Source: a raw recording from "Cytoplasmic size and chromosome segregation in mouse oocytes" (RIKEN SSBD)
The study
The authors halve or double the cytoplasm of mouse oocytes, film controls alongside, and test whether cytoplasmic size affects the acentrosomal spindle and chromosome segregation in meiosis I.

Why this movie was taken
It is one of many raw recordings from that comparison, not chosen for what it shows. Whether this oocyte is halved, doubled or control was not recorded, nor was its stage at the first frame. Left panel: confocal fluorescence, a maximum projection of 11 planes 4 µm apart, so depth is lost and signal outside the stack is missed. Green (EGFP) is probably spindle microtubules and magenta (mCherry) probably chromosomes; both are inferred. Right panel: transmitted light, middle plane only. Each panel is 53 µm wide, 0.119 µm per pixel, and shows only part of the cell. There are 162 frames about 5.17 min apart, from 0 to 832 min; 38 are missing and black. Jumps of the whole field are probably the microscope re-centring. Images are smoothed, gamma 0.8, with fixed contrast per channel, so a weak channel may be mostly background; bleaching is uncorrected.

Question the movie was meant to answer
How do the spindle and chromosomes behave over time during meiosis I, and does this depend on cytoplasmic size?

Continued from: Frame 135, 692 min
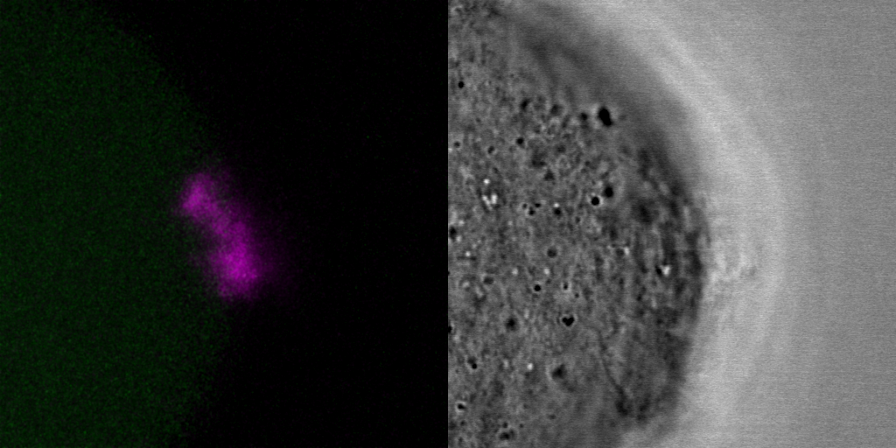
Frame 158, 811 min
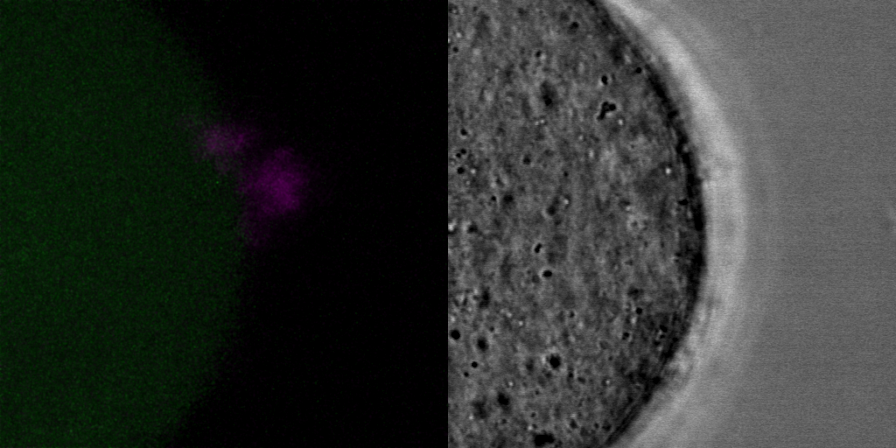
The dead polar body keeps breaking down while the oocyte beside it stays intact. Its chromatin, still a continuous strip along the oocyte surface at 713 min, has split into two patches by 729 min. One end then spreads away from the oocyte and becomes lobed, and small pieces appear well apart from the main mass, one at 744 min and another at 781 min, each some 13 to 14 µm away. By 811 min two dim, blurred patches remain, with the larger mainly outside the oocyte outline.

The chromatin signal holds steady from 651 to 719 min, falls to about 60% by 781 min and to under a third by 811 min. Steady bleaching would not give that delayed drop, so digestion by nucleases and proteases, loss of fragments or movement out of the stack are likelier causes. No microtubule reporter recovers around the remains, consistent with irreversible lysis.

The granular remains beside the oocyte are no longer visible in the middle plane at 811 min, though the oocyte margin has also sharpened, so a focus change or roll may account for their loss.

The oocyte retains its soluble reporter, even granular cytoplasm and smooth outline, so polar-body death has not visibly harmed it. Unfertilized oocytes normally wait in metaphase II, but the spindle is out of view, so that arrest and the final alignment of the dyads cannot be confirmed.

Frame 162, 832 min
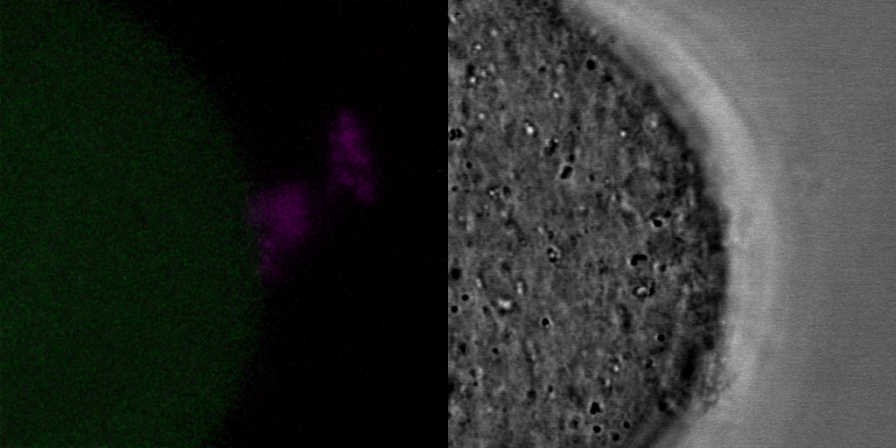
The dead polar body's remains go on coming apart physically while the oocyte stays intact. Their smaller chromatin patch moves from about 8 to 12 µm from the larger one by 822 min, then keeps roughly that distance as it swings from the oocyte margin to some 14 µm outside it by 832 min. The larger patch stays against the oocyte, so movement of the whole field cannot explain this. With no membrane or spindle holding them, the fragments are probably drifting passively, perhaps on a turning remnant; this is not chromosome segregation. The smaller patch is as distinct as before, so this interval shows dispersal rather than further digestion.

Granular material is again visible along the oocyte margin by 827 min, so the loss I noted at 811 min was probably a matter of focus.

The oocyte keeps its diffuse reporter and granular cytoplasm, but its meiosis II spindle remains out of view. Recording ends with meiosis I complete and metaphase II arrest unconfirmed; with size class unknown, this cell alone cannot test the cytoplasmic-size effect.

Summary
An oocyte must build a spindle without centrosomes, pair-separate its homologs and discard one set in a polar body. This cell leaves prophase I arrest when its germinal vesicle breaks down between 52 and 62 min. Microtubules fill the chromatin by 72 min and form a ball by 103 min, probably driven by chromosomal Ran-GTP and organizing centres. Spindle shape then fluctuates. Two bivalents lie beyond one end at 227 min and are recaptured by 284 min. The belt seen near 351 min opens again at 372 min, narrows and reopens, partly through tilt, and never becomes a tight plate. The spindle's projected gap to the cortex shrinks from about 9 µm at 212 min to 4 µm by 326 min and 2 to 3 µm by 455 min. Homologs split at about 460 min, roughly 6.5 to 7 hours after breakdown; a protrusion appears by 465 min, and the central spindle pinches by 527 min. Its last microtubule link fades by 558 min, when a meiosis II spindle already stands. The polar body lyses between 641 and 651 min, and its remains disperse by 832 min. The oocyte stays intact, with metaphase II arrest unconfirmed.

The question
The movie partly answers the question: it shows how the spindle and chromosomes behave, but not whether cytoplasmic size matters. Frames at 103 to 351 min show slow, fluctuating bipolarization, loose alignment and gradual approach to the cortex; those at 455 to 496 min show homolog separation. Two bodies trail the inner set at 465 min and cannot be told from it by 470 min. No laggard is evident at 496 min, but projection, rolling and missing frames could hide one. The clearest prometaphase frames resolve 18 to 20 chromatin bodies, close to the 20 bivalents expected, but neither daughter set can be counted, so accurate segregation is unproven.

The size effect is not answered. Better-fitted outlines give a diameter of about 67 to 76 µm, close to the 70 to 80 µm usual for mouse oocytes (PMC4728387), so a halved cell is less likely. These arcs are partial, however: a sister recording that starts with two germinal vesicles, so is presumably doubled, reads only about 75 to 79 µm by the same method. The single germinal vesicle here does not exclude added cytoplasm without a nucleus.

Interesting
Anaphase begins without a tight plate (424 to 460 min), after late recapture of two bivalents. The checkpoint may have been satisfied by attachments despite the scatter, or have tolerated a few poor ones; earlier work reports that rare misaligned bivalents do not block meiosis I (PMC3898714), while another study finds that a single bivalent can inhibit anaphase (PMC3220673). I am moderately sure that the plate is loose, because tilt exaggerates scatter. Three-dimensional kinetochore tracking with a Mad2 reporter, with and without Mps1 inhibition, would test this.

The polar body is about 27 µm across. It draws in its lobe and rounds up with little gain in size before lysing, while the oocyte keeps its reporter. This suggests prior abscission, then failure of the polar-body cortex and membrane. Lysis is fairly certain; its cause is unknown, and osmotic stress or phototoxicity is possible. A membrane dye, caspase reporter, osmotic changes and unilluminated controls could separate these explanations.

One chromatin body, probably a dyad, sits at the polar-body-facing end of the meiosis II spindle from 558 to 584 min. It could be a late-congressing dyad, a prematurely separated chromatid or a segregation error. I have low confidence in any of these. Kinetochore labelling with full-depth stacks, then a metaphase II chromosome count, would decide.

